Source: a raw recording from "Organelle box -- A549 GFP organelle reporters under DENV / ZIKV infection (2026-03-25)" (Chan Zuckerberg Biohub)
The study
Live A549 human lung adenocarcinoma cells, each well carrying one GFP-tagged marker (NPM1, H2BC21, ACTB, SLC3A2 or G3BP1), were imaged in 3D every 6 h on a spinning-disk confocal under four conditions: two uninfected replicate wells, Dengue virus and Zika virus. The collection allows each marker to be compared across conditions.

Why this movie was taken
It is one field of an uninfected control well (B5), a reference for the infected wells. Left: GFP-tagged G3BP1, listed as a stress granule marker; archive maximum projection, which may not span the full cell depth, shown at reduced size with gamma 0.7 and fixed contrast, so the brightest parts can saturate. Right: label-free phase of the same field, one plane, reconstructed from brightfield. Scale 0.353 µm per pixel. There are only 4 frames, at 0, 6, 12 and 18 h after the first; filming began a few hours after virus was added to the infected wells. Cells can move, divide or detach unseen between frames. Bleaching, drift and focus are uncorrected. There is no nuclear or infection channel. The field was not chosen for any event and may be uneventful.

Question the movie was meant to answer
Without virus, how is the G3BP1 signal distributed within cells, and do its distribution or brightness, or the cells' number, shape and arrangement, change over 18 h?

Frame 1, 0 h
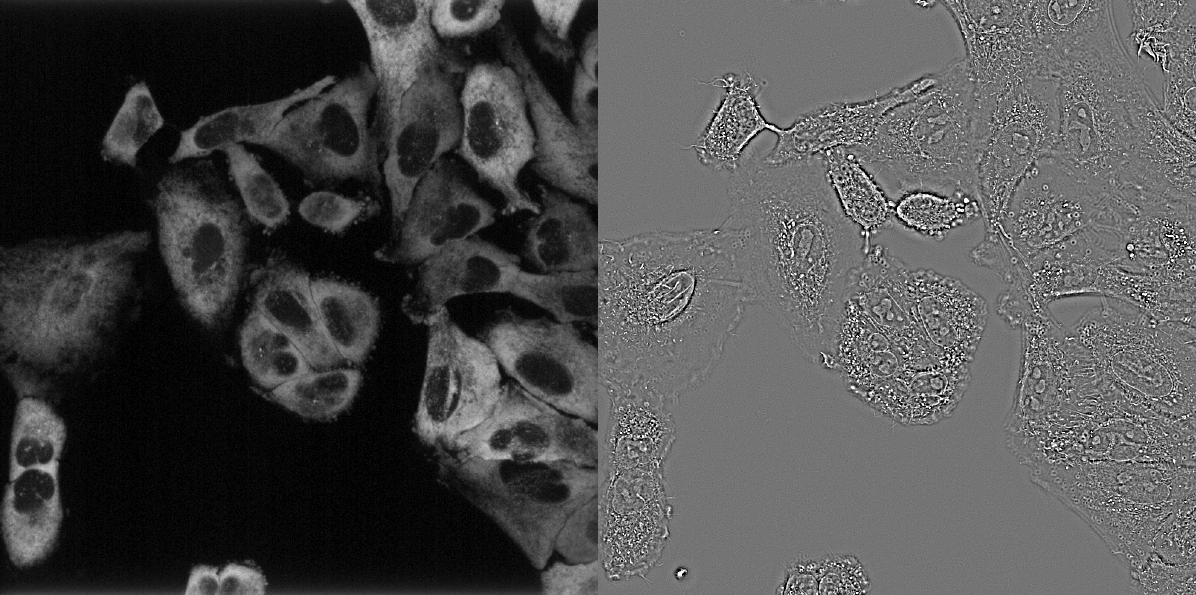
These A549 cells are lung adenocarcinoma epithelium growing as a patchy sheet, and their GFP-tagged G3BP1 is an RNA-binding protein that works as a switch. From other work, while ribosomes occupy most mRNA, G3BP1 stays dispersed in the cytosol; when stress halts translation initiation, untranslated mRNA is released, binds G3BP1 and drives it to condense into stress granules. Dengue and Zika viruses are reported to interfere with this response (PMC6613768), so these virus-free cells set the baseline for G3BP1 and for the cells' growth and movement.

The cells now look largely unstressed. G3BP1 fills their cytoplasm almost evenly and is mostly kept out of the nuclei, which appear as dark ovals or lobes. A few cells hold small specks beside the nucleus, too sparse and faint to call stress granules. One nucleus is crossed by a bright stripe, probably cytoplasm lying in a deep fold of its envelope. Signal differs between neighbours, which may reflect expression or cell thickness: the broad, flat cell at the sheet's open side is dim.

Four or so cells form a tight island with narrow, dark borders, perhaps a small clone. Just above it, two small, high-contrast, blebbing cells are joined by a short, thin neck and have indistinct nuclei, so they are probably sisters that have just divided and not yet spread. A third small cell, tethered to an elongated neighbour by a thin strand, could be another recent daughter or simply poorly spread. Open substrate leaves room to spread and divide.

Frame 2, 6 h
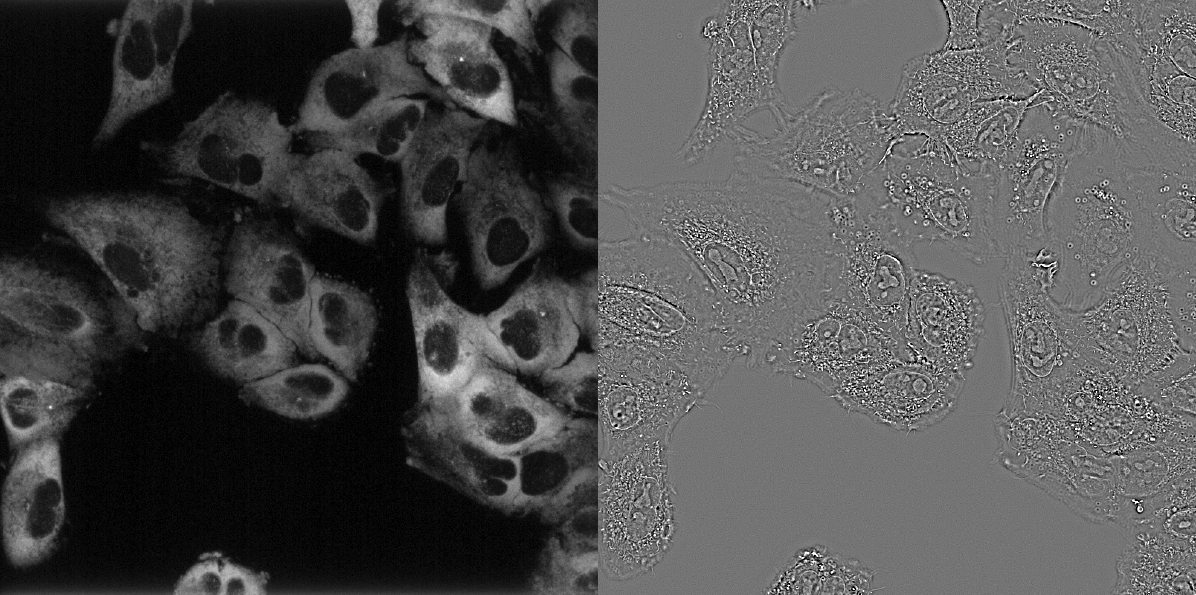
The unstressed cells keep G3BP1 dispersed while they spread and rearrange. It still fills the cytoplasm and stays out of the nuclei, with only one or a few specks beside some nuclei. Scattered specks like these, without granules throughout the cytoplasm, argue against a general block in translation initiation, although a granule response shorter than 6 h could have gone unseen.

The small, joined cells above the island are no longer recognisable, and flatter, broader cells occupy that area. They were probably new sisters that separated and flattened as they re-entered interphase, though migration or replacement is possible. The elongated cell beside the island appears to have fanned out toward the dim, flat cell, and its G3BP1 looks fainter, perhaps because its cytoplasm is thinner.

The four-cell island persists with its borders, but its upper members reach outward. The paired cells at the sheet's open edge, with closely opposed nuclei earlier, have moved their nuclei apart, as recent sisters might. The striped nucleus now appears unstriped, if this is the same cell, suggesting that its fold opened or turned.

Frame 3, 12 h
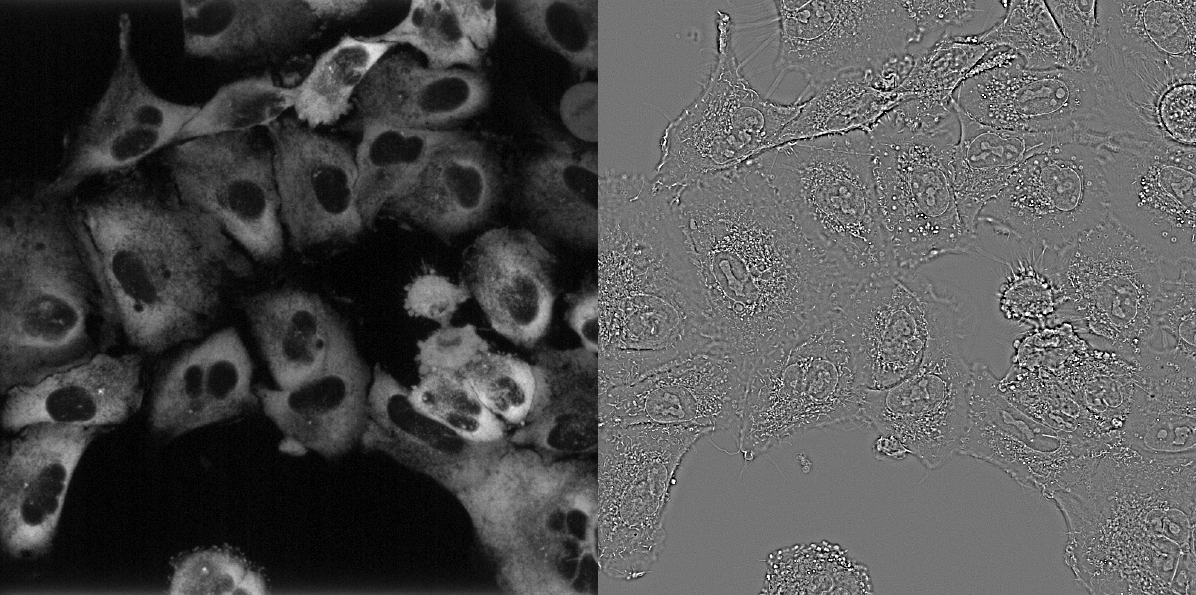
The unstressed cells keep growing: one pair is probably finishing division. Beside the sheet's inner gap, two small, blebbing cells are joined by a narrow neck, and each holds a compact, bar-like G3BP1-poor region, as expected of reforming nuclei late in cytokinesis. The bright, compact pair beneath, with lobed nuclei and a straight shared border, may be slightly older sisters still flattening. A rounded cell at the field's edge bears radiating retraction fibres and has no dark nucleus, only a faint G3BP1-poor bar across its middle. This fits a mitotic cell whose envelope has broken down and whose chromosomes are lined up on a plate.

Thickness alone does not explain which cells are bright. The rounded cell should be among the thickest, yet its G3BP1 signal is only about a quarter of that in the flatter, bright pair. Cells therefore probably differ in how much tagged G3BP1 they contain.

The four-cell island has loosened: one apparent member stands apart, two remain joined, and the fourth cannot be followed. G3BP1 stays dispersed, even in the probable dividing pair, with only sparse specks, so growth and rearrangement proceed without an evident stress-granule response.

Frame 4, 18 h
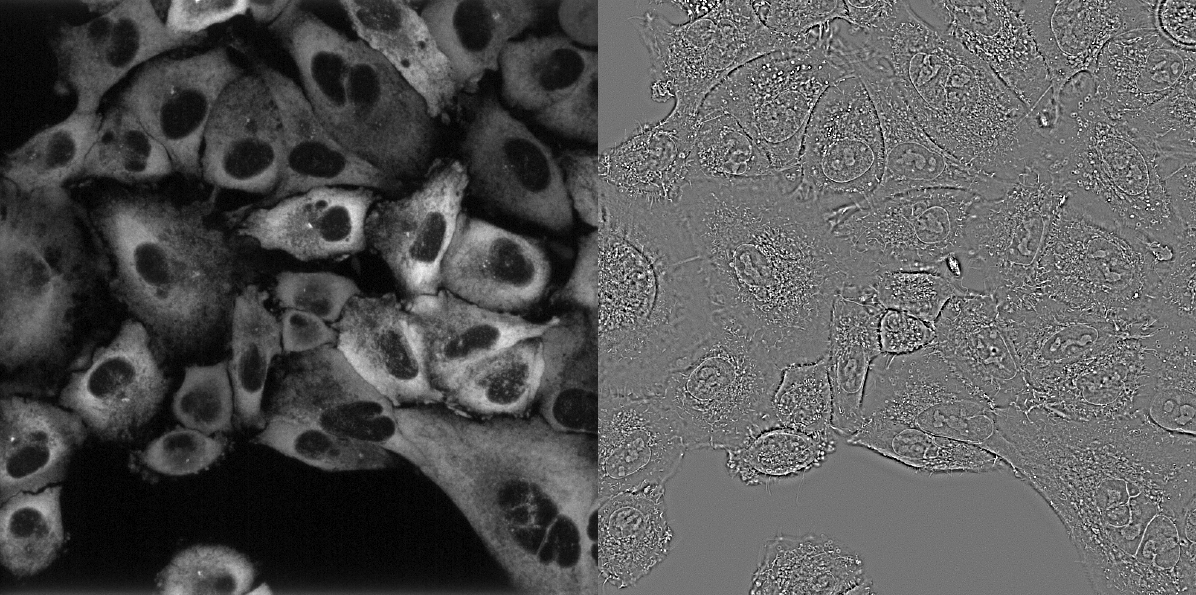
The unstressed cells fill space while division probably continues. The blebbing pair is gone, and spread cells with smooth, oval, G3BP1-poor nuclei occupy its area. This fits daughters that finished cytokinesis and rebuilt their nuclei, though individual cells cannot be matched across 6 h. Together with nearby cells, they have largely closed the inner gap, whose bare area fell from roughly 1,800 to under 300 µm². Near the field's corner, a rounded, high-contrast cell again lacks a dark nucleus, so it is probably mitotic; it may be the rounded cell seen before or another.

Where the loosened island lay, several small cells now sit in close pairs. They are probably new daughters from divisions between frames, although migration could contribute.

The bright group stays brighter than its neighbours after flattening, whereas the small, compact cells are dimmer. This strengthens the case that cells differ in G3BP1 level; whether daughters inherit that level is a guess. The broad cell at the open edge keeps a multilobed or multiple nucleus, with G3BP1-containing cytoplasm between its parts, perhaps reflecting an earlier failed division.

G3BP1 remains dispersed with only sparse specks beside nuclei. Over 18 h, this control therefore shows growth and rearrangement, with no evident stress-granule response at the sampled times.

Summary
In A549 cells, G3BP1 works as a switch. From other work, it stays dispersed while ribosomes occupy most mRNA and condenses into stress granules when untranslated mRNA accumulates. These virus-free cells kept it dispersed in the cytoplasm and largely out of intact nuclei at every sampled time, while the sheet reorganised around it. At 0 h they formed a patchy sheet with a tight four-cell island and two small, blebbing cells joined by a thin neck, probably new sisters. By 6 h broad cells occupied the area of the small ones, and the island's upper members were reaching outward. At 12 h the island had loosened, another blebbing pair joined by a narrow neck was probably finishing cytokinesis, and a rounded cell at the field's edge looked mitotic. By 18 h spread cells had largely closed the inner gap, small, paired cells, probably new daughters, sat near the former island, and a rounded, probably mitotic cell was again present. Spreading, migration and division probably all contributed, but cells could not be matched across 6 h gaps.

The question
The movie answers this partly. All four frames clearly show G3BP1 spread through the cytoplasm, largely excluded from nuclei, with only sparse specks and no evident stress-granule response. The absence is informative, because fields from the Zika and Dengue wells, shown at the same contrast, contain cells filled with bright G3BP1 puncta. Granules that formed and dissolved between frames would be missed. Brightness varies strongly between cells, to a similar degree in all four frames, and the typical level shows no clear trend; uncorrected bleaching and focus limit that reading. Shape and arrangement clearly change: the island loosens between 6 and 12 h, and the inner gap mostly closes between 12 and 18 h. The cells cover about 54% of the field at 0 h and 79% at 18 h and appear more numerous, but movement across the field's edges prevents a division rate.

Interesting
1. Specks beside some nuclei appear at every time without wider granules. They could be small G3BP1 condensates, lysosome-associated G3BP1 (reported elsewhere, PMC8586448) or autofluorescent lysosomes. I am unsure which. Staining for TIA1, poly(A) RNA and LAMP1, with untagged cells as a control, would separate these.

2. A bright group at 12 h is probably the bright, flatter group at 18 h, while small, compact cells and the thick, rounded cells are dim, so thickness alone cannot set brightness. Lineages may inherit different G3BP1 levels, which could alter their threshold for granule formation; I am fairly confident that levels differ, much less so about inheritance. Lineage tracking with a volume marker, followed by arsenite, would test both.

3. The broad cell at the sheet's open edge has nuclear parts separated by G3BP1-containing cytoplasm at 12 and 18 h. This could reflect failed cytokinesis, nuclear lobing or overlapping cells. I am fairly confident of the unusual nucleus, not its origin. DNA, lamin and membrane labels in 3D, imaged every few minutes, would distinguish these.

